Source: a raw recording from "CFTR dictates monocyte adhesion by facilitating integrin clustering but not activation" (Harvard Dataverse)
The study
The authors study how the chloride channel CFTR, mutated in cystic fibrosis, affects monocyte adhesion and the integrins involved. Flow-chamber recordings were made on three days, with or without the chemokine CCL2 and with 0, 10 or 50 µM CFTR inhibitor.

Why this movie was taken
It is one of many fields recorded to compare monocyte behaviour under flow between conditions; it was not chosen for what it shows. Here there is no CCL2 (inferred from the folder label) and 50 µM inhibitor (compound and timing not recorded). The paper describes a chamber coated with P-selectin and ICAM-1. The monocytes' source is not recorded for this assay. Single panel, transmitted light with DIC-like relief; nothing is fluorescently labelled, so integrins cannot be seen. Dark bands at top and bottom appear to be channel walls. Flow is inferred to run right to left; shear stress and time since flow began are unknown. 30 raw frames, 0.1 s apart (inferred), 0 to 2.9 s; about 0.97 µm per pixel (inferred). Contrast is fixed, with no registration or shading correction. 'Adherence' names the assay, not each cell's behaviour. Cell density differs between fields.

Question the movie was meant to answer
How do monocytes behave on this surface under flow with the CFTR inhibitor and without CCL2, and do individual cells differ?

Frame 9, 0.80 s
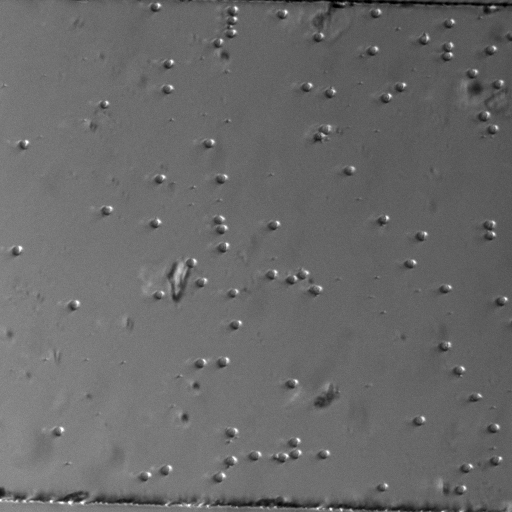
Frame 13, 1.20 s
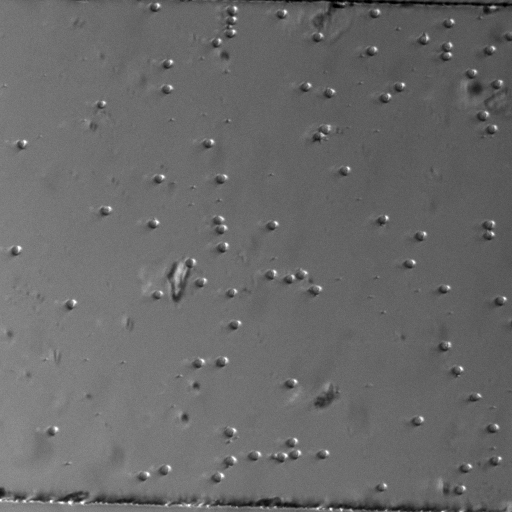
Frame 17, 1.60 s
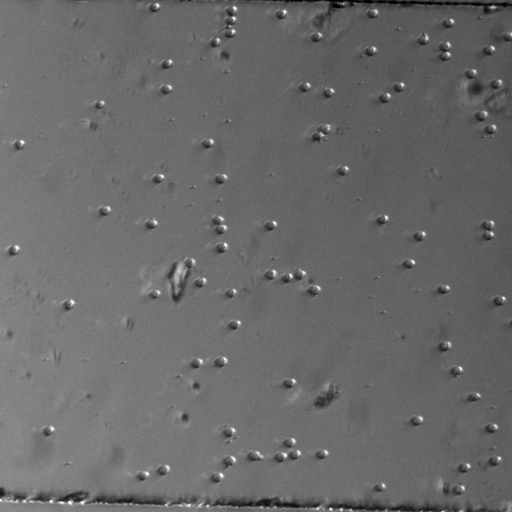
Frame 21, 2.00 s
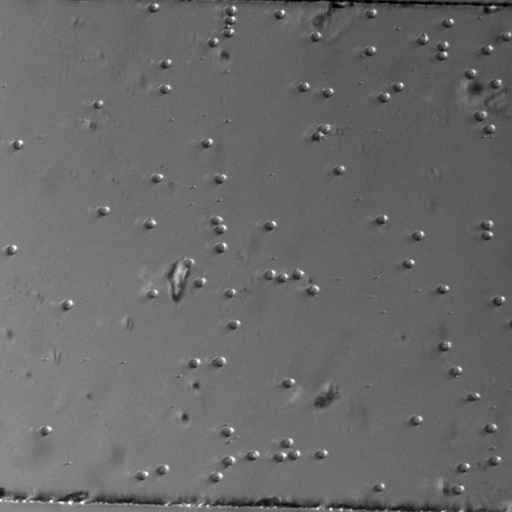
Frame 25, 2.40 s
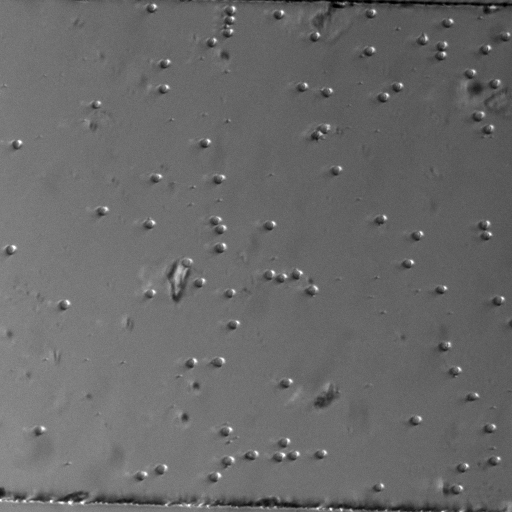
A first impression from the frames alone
A small particle passes from one monocyte to the next and crosses over each cell. Seen: a particle sits at the downstream side of one monocyte, crosses the gap at about 1.2-1.4 s, rests against the upstream side of the next, appears over its face at about 1.8-2.3 s and is at its downstream side by about 2.7 s. The carrier monocyte moves only a few µm meanwhile. A fixed mark on a cell rolling without slip would need about half a circumference of cell travel to go from rear to front, so the particle seems to move over the cell surface, or the cell spins faster than it advances. Established: activated platelets carry P-selectin, which binds monocyte PSGL-1. Guess: a platelet or vesicle is itself rolling on the monocytes and being handed downstream. Its identity is unknown.

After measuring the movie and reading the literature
A speck hops between monocytes, crossing each one
In one of six movies of flowing liquid, a single speck a few micrometres across moved over one white blood cell, lingered at its downstream edge, jumped to the next cell and moved over that one too, much faster than the cells themselves were rolling.

No test of cause could be run: nothing is labelled, no blocking antibody was used, and the view is from one direction at 10 frames per second. What follows is one speck, one transfer and two crossed cells among 63 tracked, in one of six movies.

The monocytes roll slowly from right to left. A speck a few micrometres across travels the same way but much faster, over two of them. It is on the face of the first cell in frames 3-5 and at its downstream edge by frames 6-7. It lingers there until frame 13, creeping about 1 px relative to the cell. In frame 14 its signal at that cell roughly halves; in frame 15 it is on the upstream side of the next cell. By frame 30 it is at that cell's downstream edge. A control cell gives residuals of 3-6 grey levels, against up to 63 for the speck. The frames are raw, single images with fixed contrast and no projection, averaging or registration, and drift and repeats are excluded, so processing did not produce it. Two limits remain: transmitted light superimposes depth, so 'over' could be beside or under, and the 3 s excerpt cuts off the start and end.

The speck is not a mark on a rolling cell. It changes cells, and it moves 15 px across the second while that cell advances 2.8 px; half a turn without slip would need about 23 px. It moves about 10 um/s over the second cell but about 60-120 um/s or more in the gap. The 0.6 s hold and sudden release suggest a bond giving way, but this was seen once, and slow flow near a cell could explain part of it. The smear in the gap is only weak support.

Its identity is open: platelet, cell fragment, vesicle or debris.

No second small-speck relay was found in five other movies, but the search caught one of two known crossings, so this says little. Two loosely related events at cell size occurred without inhibitor: a loosened cell caught upstream of another, and a cell-sized body passing over a near-stationary cell. Nothing links the event to CFTR inhibition. Fixed debris that a cell moves off looks different.

The source paper could not be opened; its record does not mention this. The nearest opened paper shows microjumps on tether breakage in rolling neutrophils. What remains new is a description of one small body passing over two rolling monocytes. The next test is CD41/CD62P labelling, blocking antibody and a faster side view.

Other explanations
1. Mark fixed to a rotating cell. Against: it leaves A, and crosses B 7-8 times faster than no-slip rotation; slip would mean less rotation. About 3%. B spinning faster than it advances after catching the speck cannot be seen directly: about 5%.
2. Two different particles. Against: one vanishes as the other appears in adjacent frames of the same row, with similar scores (754; 601-676). Not excluded at 10 frames/s, since the gap itself is only seen as a faint smear. About 5%.
3. Fixed debris that a cell moves off. It occurs in other6 at (486,473). Against here: this speck moves about 46 px in the laboratory frame. Below 1%.
4. Purely hydrodynamic slowing near a cell, without bonds. Fits the slow passage up B; fits the downstream hold and sudden release less well. About 20%.
5. Bleb or tether remnant shed by A. It already lies over A's face in frames 3-5, so it would have to come from another cell; overlaps the fragment option. About 10% as identity.
6. Effect of the CFTR inhibitor. Cannot be judged from one event; the related cell-sized events were both without inhibitor.

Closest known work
Nearest opened: PMC4928115 (passages), neutrophils rolling on P-selectin in a side-view chamber. Same: tethers bear load, and a tether break gives a sudden forward microjump, as in hold and release. Differs: the cell jumps on the coating. Left as new: one small body passing over two rolling monocytes in succession, described, not explained.
PMC13685610 (passages): by its abstract a follow-up to the cystic fibrosis monocyte work; no such event in the passages.
PMC8230032 (not opened, abstract): review of leukocyte tethers.
PMC4859536 (not opened, abstract): platelets already adherent in venules capture leukocytes, with PSGL-1 bound by P-selectin; same molecules as the guess, reversed geometry.
From memory only, not tested: secondary capture of leukocytes by leukocytes or their fragments, and platelets rolling on neutrophils. Ten searches returned no paper whose title or opening describes this relay; only open papers are covered, by title and abstract.

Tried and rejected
- First crop showed the channel wall, not the row.
- Automatic search for specks crossing cells, two versions: found the B crossing, missed A; the inspected hits elsewhere were neighbouring or released cells or fixed debris; several were not inspected. Counts per condition not used.
- First smear test gave a negative mean from a poor baseline; the later box test is itself confounded.
- Fast streaks up to 285 px in one frame: dropped as a speed reference, because the smoothing lengthens them, the height is unknown and there was no control for chance streaks.
- Debris registration noisy (up to 1.1 px); wall used instead.

